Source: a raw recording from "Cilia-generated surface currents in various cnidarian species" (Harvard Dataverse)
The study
Live cnidarians of many groups (corals, anemones, corallimorpharians, zoanthids, octocorals, hydrozoans, jellyfish and others) were filmed after a concentrated suspension of fluorescent beads was applied, to survey whether and how water moves along the body surface. There are usually three specimens per species; no treatments or controls are recorded.

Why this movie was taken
It is one of three Cladonema recordings. Cladonema is a hydrozoan with polyp and medusa stages; the stage filmed and its orientation are not recorded. Beads (1-5 µm) are the bright dots, clumps or clouds, and discs when out of focus. Cilia are not labelled and no tissue stain is recorded. It is a single-view magnified colour video under red fluorescence lighting; a round black border is the edge of the optics. The excerpt covers 12.0 to 32.0 s of a 122 s video, chosen for a steady view: 300 frames, 0.0667 s apart, one frame in two kept, shrunk 2.25x, dark margins cropped. Scale and time of bead application are unknown. Beads can also move by sinking, leftover flow or the animal's own movements, and can stick in mucus.

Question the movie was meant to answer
Do beads move near the animal's surface, and if so where, in what direction and how steadily?

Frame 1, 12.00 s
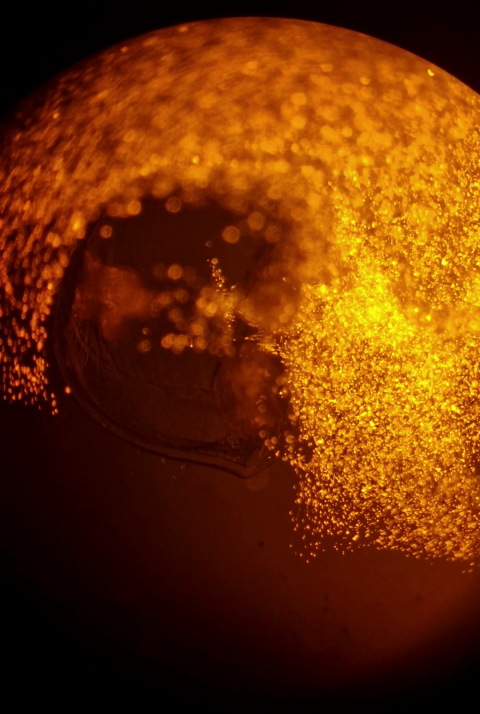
The transparent, bell-shaped body with a pale mass hanging inside identifies this *Cladonema* as a medusa, probably lying on its side with its apex away from the densest bead cloud and its opening toward it. The mass projecting from the inner apex is probably the manubrium, the feeding stalk that carries the mouth. In hydromedusae generally, striated epitheliomuscular cells lining the subumbrella contract to expel water through the opening narrowed by the velum, then the elastic mesoglea recoils and the bell refills. Epithelial cilia can move water more slowly and steadily between pulses. The beads test whether such surface flow exists here, and must separate it from pulses, sinking and leftover currents.

The bell is now rounded and open, consistent with relaxation, though one frame cannot show whether it is pulsing. Beads lie over the cavity near the presumed manubrium tip; some may already be inside, but the defocused ones could be above or below the bell. A short file of sharper beads there, with streaks near the presumed opening, could mark inflow, a mucus strand or a tentacle. Outside the apical wall, beads look drawn out parallel to the bell, but at the edge of the optics that shape is probably distortion and says nothing reliable about flow.

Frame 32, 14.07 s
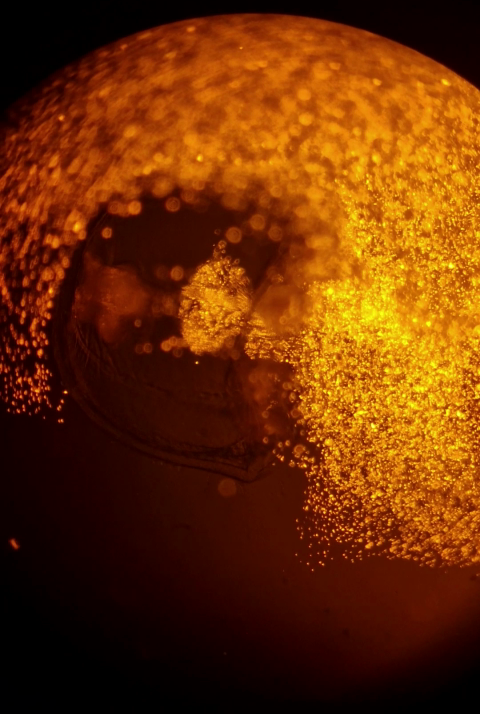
The medusa is drawing bead-laden water into its subumbrellar cavity as its bell slowly expands. A narrow stream of streaked beads from the dense cloud crosses a thin edge, probably the velum, and inside it spreads in all directions away from the opening, making a rounded plume that grows in every interval toward the manubrium.

The expansion is small but steady: the one clearly visible side wall moves outward by a percent or two of the bell's width, the tentacle-bearing margin moves a few percent of the bell's length away from the apex, and the inward-bowed velar edge straightens, while the apex barely moves. Enlarging the cavity would itself pull water in. The likely drive is elastic recoil or gradual relaxation of the bell muscle after a contraction before the excerpt, although no contraction is seen in this interval. Cilia or leftover flow may add to it; sinking suspension explains the coordinated bell movement poorly.

The file of beads stays a distinct row at the plume's edge, so mucus or tissue may hold it. Several defocused beads keep their place relative to the bell and are probably stuck or in still water.

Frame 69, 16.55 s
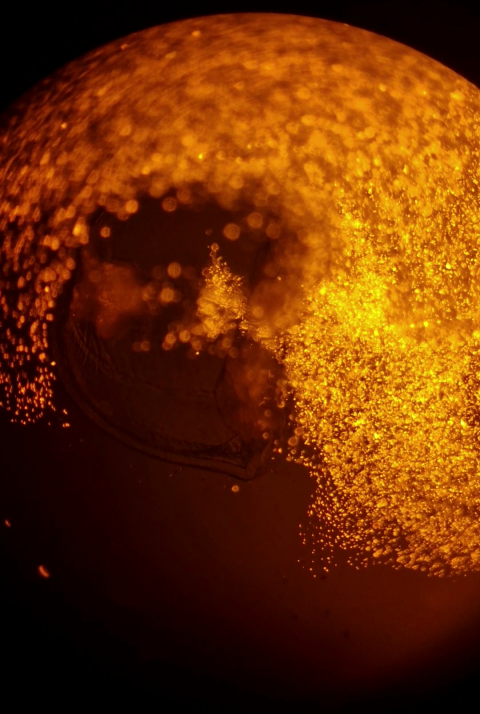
The medusa contracts and expels its plume. Filling continues at a nearly steady pace, enlarging the plume by about half after 14.07 s, until the margin jerks toward the apex at about 15.6 s. The tentacle-bearing margin is pulled in by roughly 3% of the bell's length within 0.4 s and goes on creeping inward, the velar edge bows inward again, and the visible side wall starts to draw in more slowly. The apex moves little, so this is a local, weak contraction and not a full swimming stroke.

Beads inside reverse at once: those that had been fanning away from the presumed velar opening now converge on it, at least twice as fast as they came in. The plume loses nearly three quarters of its area by 16.55 s. Fast emptying timed to tissue shortening fits muscle squeezing the cavity; cilia or sinking would not reverse so abruptly. Subumbrellar, marginal or velar fibres could be responsible, and some beads may also leave focus.

The file of beads persists at the shrinking plume's edge, so mucus or tissue probably holds it. Outside, a lone bead comes into focus while debris drifts steadily on, a background motion independent of this event.

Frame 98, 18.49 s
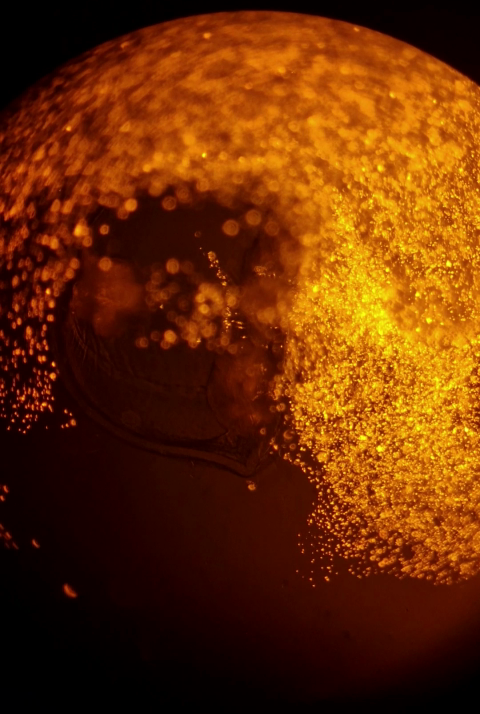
The medusa contracts a second time and clears what was left of its plume. The remnant thins slowly until about 17.2 s; then the visible side wall pulls inward by about 2% of the bell's width in half a second, the margin moves further toward the apex, and the streaked stream through the opening and most remaining sharp beads vanish by about 17.6 s. The first event mainly shortened the bell from margin to apex, whereas this one narrows it, so different parts of the subumbrellar and marginal muscle probably dominate in turn. Bell and margin reach their most contracted position at about 18.0-18.4 s, with the dense cloud now against the margin.

Two weak squeezes 1.7 s apart look like a short bout of contraction, too small for a full swimming stroke. The few short dashes left near the opening then hardly shift, so they are probably held or lie in almost still water.

One defocused bead glides from beside the plume past the presumed manubrium toward the apex, slowing slightly and unaffected by the second squeeze, so it may lie outside the cavity. The bead file survives, strengthening the case that mucus, a tentacle or a tissue edge holds it.

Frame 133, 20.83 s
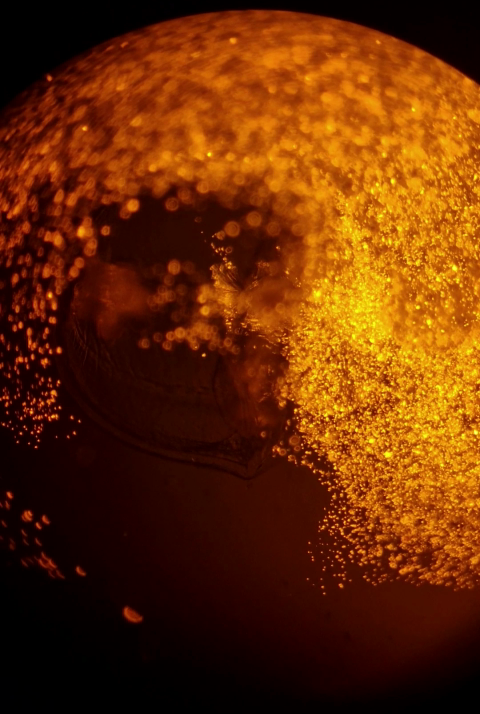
The medusa relaxes and begins to refill. From about 18.5 s the visible side wall moves steadily outward, and the margin away from the apex, regaining roughly a third of what they go on losing in a contracted bell. Beads follow late: the cavity stays nearly free of new ones until about 20.0 s. Streaks appear beside the bead file by 20.43 s, and by 20.83 s they fan out from a narrow neck at the presumed velum, with a second streaked band crossing nearby.

Because the bell is already widening, suction by the enlarging cavity is the best explanation for this second intake. The delay suggests that the first water drawn in carried few beads, or that the inlet was nearly closed until the velar edge moved aside; neither is resolved. Elastic recoil of the mesoglea or slowly fading muscle tension could drive the widening, and cilia may add to it. The exchange is therefore intermittent because the bell contracts and relaxes, although two fillings do not establish a rhythm.

The bead gliding past the presumed manubrium slows and comes to rest among the beads along the apical wall, ignoring the new inflow, so it probably lies outside the cavity.

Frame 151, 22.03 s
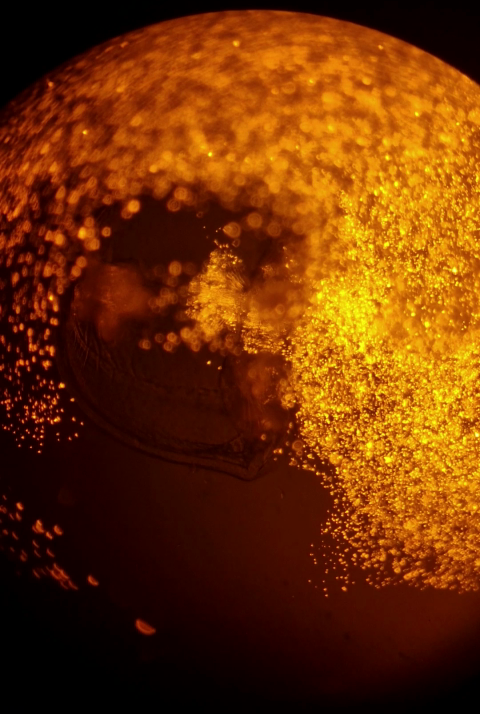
The medusa's second intake is now a sustained filling, and its direction is clear: bead-laden water enters through the presumed velar opening and spreads toward the manubrium. The plume fills out progressively from the narrow neck, with fine streaks fanning inward, while the streaked band between the outer cloud and the margin thickens by about 21.4-21.6 s and still reaches the opening at 22.03 s. Plume growth is fastest in this interval, about twice the pace that follows its start.

The bell keeps widening as it fills: the visible side wall moves a little farther outward and the tentacle-bearing margin farther from the apex, with no contraction. Filling on a slowly expanding bell fits suction during relaxation, with elastic recoil or fading muscle tension behind it. Because the cavity is growing, at least part of the intake needs no compensating outflow, and no return stream is visible. Cilia may contribute, but they are not needed to explain the timing.

Defocused beads beside the advancing plume barely move, suggesting that they are stuck or in another plane. Outside, debris keeps drifting slowly, with no visible change in the background current to explain the filling.

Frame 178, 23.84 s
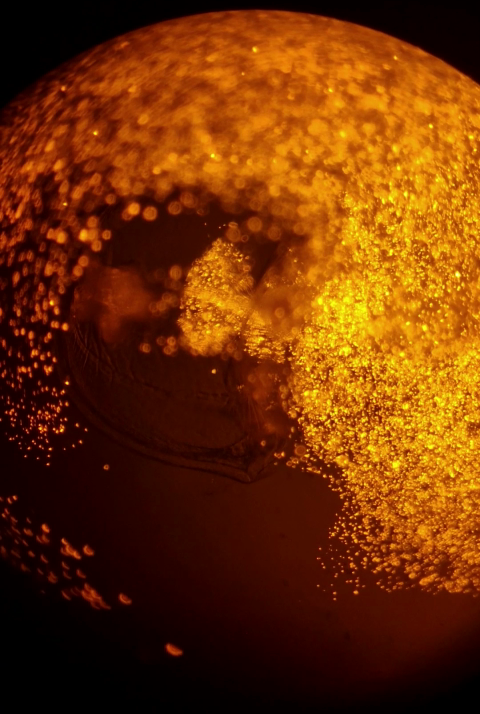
The medusa is still filling, but the intake is slowing. The bead plume widens and becomes more densely packed, its rounded front creeping toward the presumed manubrium, with most of the advance before about 23.2 s. Inside it, beads still move outward in all directions from the neck, but the fine streaks of 22.0-22.6 s give way mainly to separate beads, so water in the cavity is losing speed. Some beads remain streaked at the presumed velar neck, so supply continues.

The bell is still widening, the visible wall moving outward faster before 23.2 s than after it, in step with the plume's growth. A relaxing bell whose recoil weakens as it nears its resting shape would slow the inflow in this way; a stream spreading into a wider cavity slows too. Steady cilia are not excluded, but nothing here requires them.

The plume stays compact and its front does not clearly reach the manubrium, so no feeding contact is evident, and no contraction or emptying has followed. Outside, debris keeps drifting from the apical side toward the margin side, roughly opposite to the plume's advance, so simple carriage by that background current does not explain the intake.

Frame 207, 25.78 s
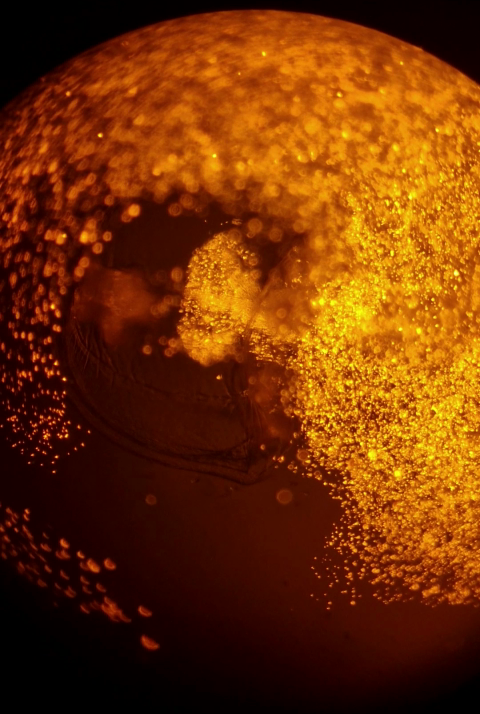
The medusa is still filling, but the intake now deepens and widens the plume instead of carrying it farther inward. The front facing the presumed manubrium stays almost fixed, while the plume spreads along the velar side and toward the bead file, gaining about a third in area. Its centre becomes denser and hazier, with fine streaks again near the presumed velum from about 24.8 s, and the neck remains streaked. Growth holds the pace it had just before 23.8 s, so the inlet jet is sustained; it probably slows in the wider cavity and turns sideways along the plume's front.

The visible bell wall is still moving outward, by less than 1% of the bell's width, so slow relaxation continues to enlarge the cavity and remains the simplest drive. Cilia could add to it. Defocused beads near the manubrium hardly move, so the flow seems confined to the inlet side.

Outside, a bead beside the margin wanders back and forth while it defocuses, unlike the smooth drift around it, so it is not evidence of outflow from the bell.

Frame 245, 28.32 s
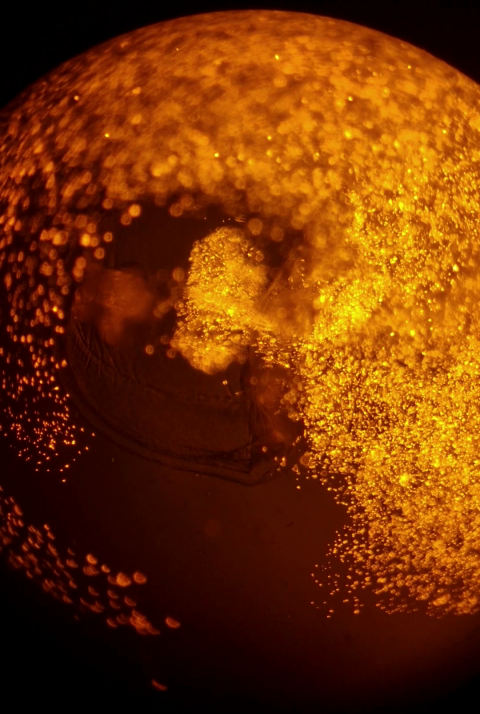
The medusa continues to take in water, and the bead plume now looks like the head of a jet entering stiller water. The streaked supply still crosses the presumed velar neck and runs into the plume, which swells into two unequal lobes on either side of that entry. The smaller lobe, farther from the bead file, pushes out a little, while the front facing the presumed manubrium barely advances. Beads on the flank nearest the margin creep sideways and slightly back toward it, so incoming water does seem to turn back along that side. In *Eutonina*, water drawn in during bell relaxation likewise rolls up inside the cavity [PMC6784291].

The bell is close to its full width: the visible wall edges outward only slightly more and has almost stopped by 28.3 s, and plume growth slows with it. The presumed velar edge looks straighter and lies farther out by the end. This filling has already lasted more than twice the visible part of the first, because no contraction has cut it short.

Outside, beads drift steadily along the apical side toward the margin side, those closest to the bell most slowly. That fits background flow dragged by the body better than cilia propelling water along the outer surface, unless these beads lie at different depths.

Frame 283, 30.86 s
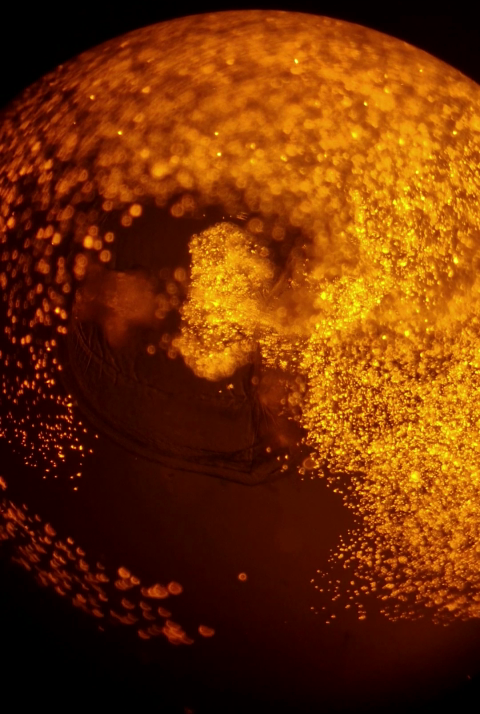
The medusa has nearly stopped enlarging its bead plume, because the bell has stopped widening. The visible side wall stays put throughout this interval, while the plume gains only about 10% in area: its two lobes lengthen slightly toward the velar side and bead file, and the front facing the presumed manubrium stays put or slips back a little. Streaks at the presumed velar neck give way mainly to separate beads by about 30.5-30.9 s as the inflow there falls to about half its earlier speed or less.

A cavity near its resting volume draws in little more water, so a completed refill explains the slowing well. The slow inflow that remains could come from circulation persisting after the refill, as in *Eutonina* [PMC6784291], from the margin still shifting outward a little, or from cilia. No contraction or emptying has begun.

Outside, one bead leaves the cloud's edge near the margin and travels toward the apical side from about 29.2 s, defocusing as it goes. It moves against the background drift, faster than it and on a zigzag path, so it is probably a small swimming organism or a bead carried by one, not return flow. Beads nearest the apical wall still lag those farther out.

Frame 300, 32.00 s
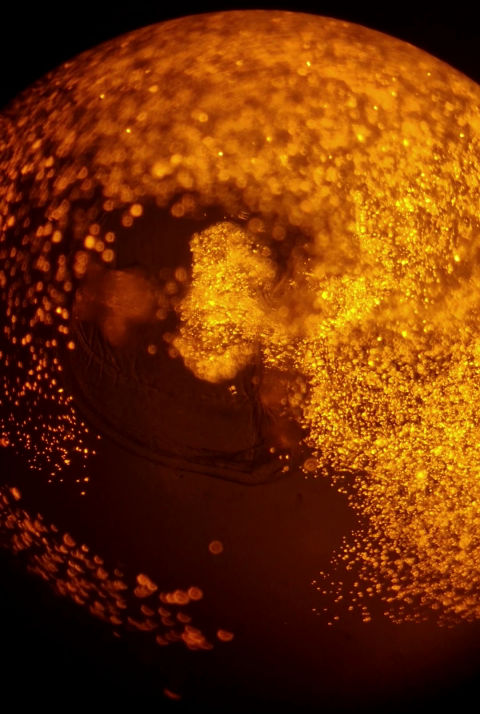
The medusa holds its expanded bell and bead-filled plume at a plateau to the end of the excerpt, with no contraction and no emptying. The visible side wall does not move; the front facing the presumed manubrium stays almost fixed and the lobe near the bead file lengthens only marginally, while beads still crowd the presumed velar neck and creep inward slowly. The refill is therefore almost complete, and the small inflow that remains probably belongs to circulation inside the cavity, to slight further movement of the margin or to cilia; these are not separated here.

This second filling, far longer than the visible part of the first, has met no contraction to end it. Emptying seems to depend on when the animal contracts and not on how full the cavity is, so a regular fill-and-empty cycle remains unsupported.

Outside, the lone bead turns toward the bell while still defocusing and keeps zigzagging while nearby beads drift smoothly the other way, which strengthens the view that it is a small swimming organism or a bead carried by one. Beads nearest the apical wall still lag those farther out, consistent with background flow slowed by the body, if depths are similar.

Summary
The medusa probably lies on its side, with its subumbrellar cavity opening toward the dense bead cloud. It fills as its bell slowly expands and empties when it contracts. From 12.0 to about 15.6 s the visible side wall and margin moved outward and a bead plume grew through the presumed velar opening. At about 15.6 s the margin jerked toward the apex and the plume's beads reversed, cutting its area by nearly three quarters by 16.55 s. A second contraction at about 17.3 s narrowed the bell and cleared most of the rest. From about 18.5 s the bell widened again; beads entered visibly from 20.0-20.4 s, and the plume swelled into two lobes by 28.3 s, then changed little to 32.0 s.

The movements are small, a few percent of bell width or length, and the apex hardly shifts, so these are weak contractions and not full swimming strokes. Elastic recoil or fading muscle tension probably drives refilling; the movie does not separate them.

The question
Partly answered. Beads clearly move through the presumed opening: inward for seconds while the bell expands, outward within about a second when it contracts, and hardly at all when the bell is most contracted. In both fillings plume growth follows the outward movement of the visible wall. Inside, flow fans out from the opening, slows, and stops short of the presumed manubrium. Along the apical outer wall, beads drift toward the margin side, slightly more slowly near the body, which fits background flow retarded by the animal.

The plume therefore demonstrates cavity exchange by bell movement, not ciliary surface flow. Cilia may still add to the slow inflow that persists after the wall stops widening at about 28 s; depth and any compensating outflow are unresolved.

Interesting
1. Refilling after two weak contractions takes about ten seconds. In swimming trachymedusae, contraction and refilling can each take about 0.3 s [PMC8180259]. Muscle tension that fades slowly, or a narrow velar inlet, may hold recoil back, so that a resting medusa ventilates its cavity gently. Confidence is high for the contraction and refill, low for what slows it. Tracking wall, velum and beads together, with and without a muscle relaxant, would separate muscle from cilia once ciliary beating under the relaxant is confirmed.

2. Incoming beads stall before the presumed manubrium. Weak contractions may ventilate only the velar side and deliver little to the mouth. Confidence is moderate for the stall and low for its feeding consequence, since depth is unknown. Imaging several depths through resting and swimming bouts, with edible particles, would test this.

3. A bead file survives both contractions, and a few of its beads still lie beyond the plume at 32.0 s, having shifted outward as the bell widened. Mucus, a tentacle or a tissue edge such as the velar rim may hold them. Confidence is moderate that they are held, low about what holds them. Lectin staining for mucus, with higher-magnification imaging, could distinguish these.

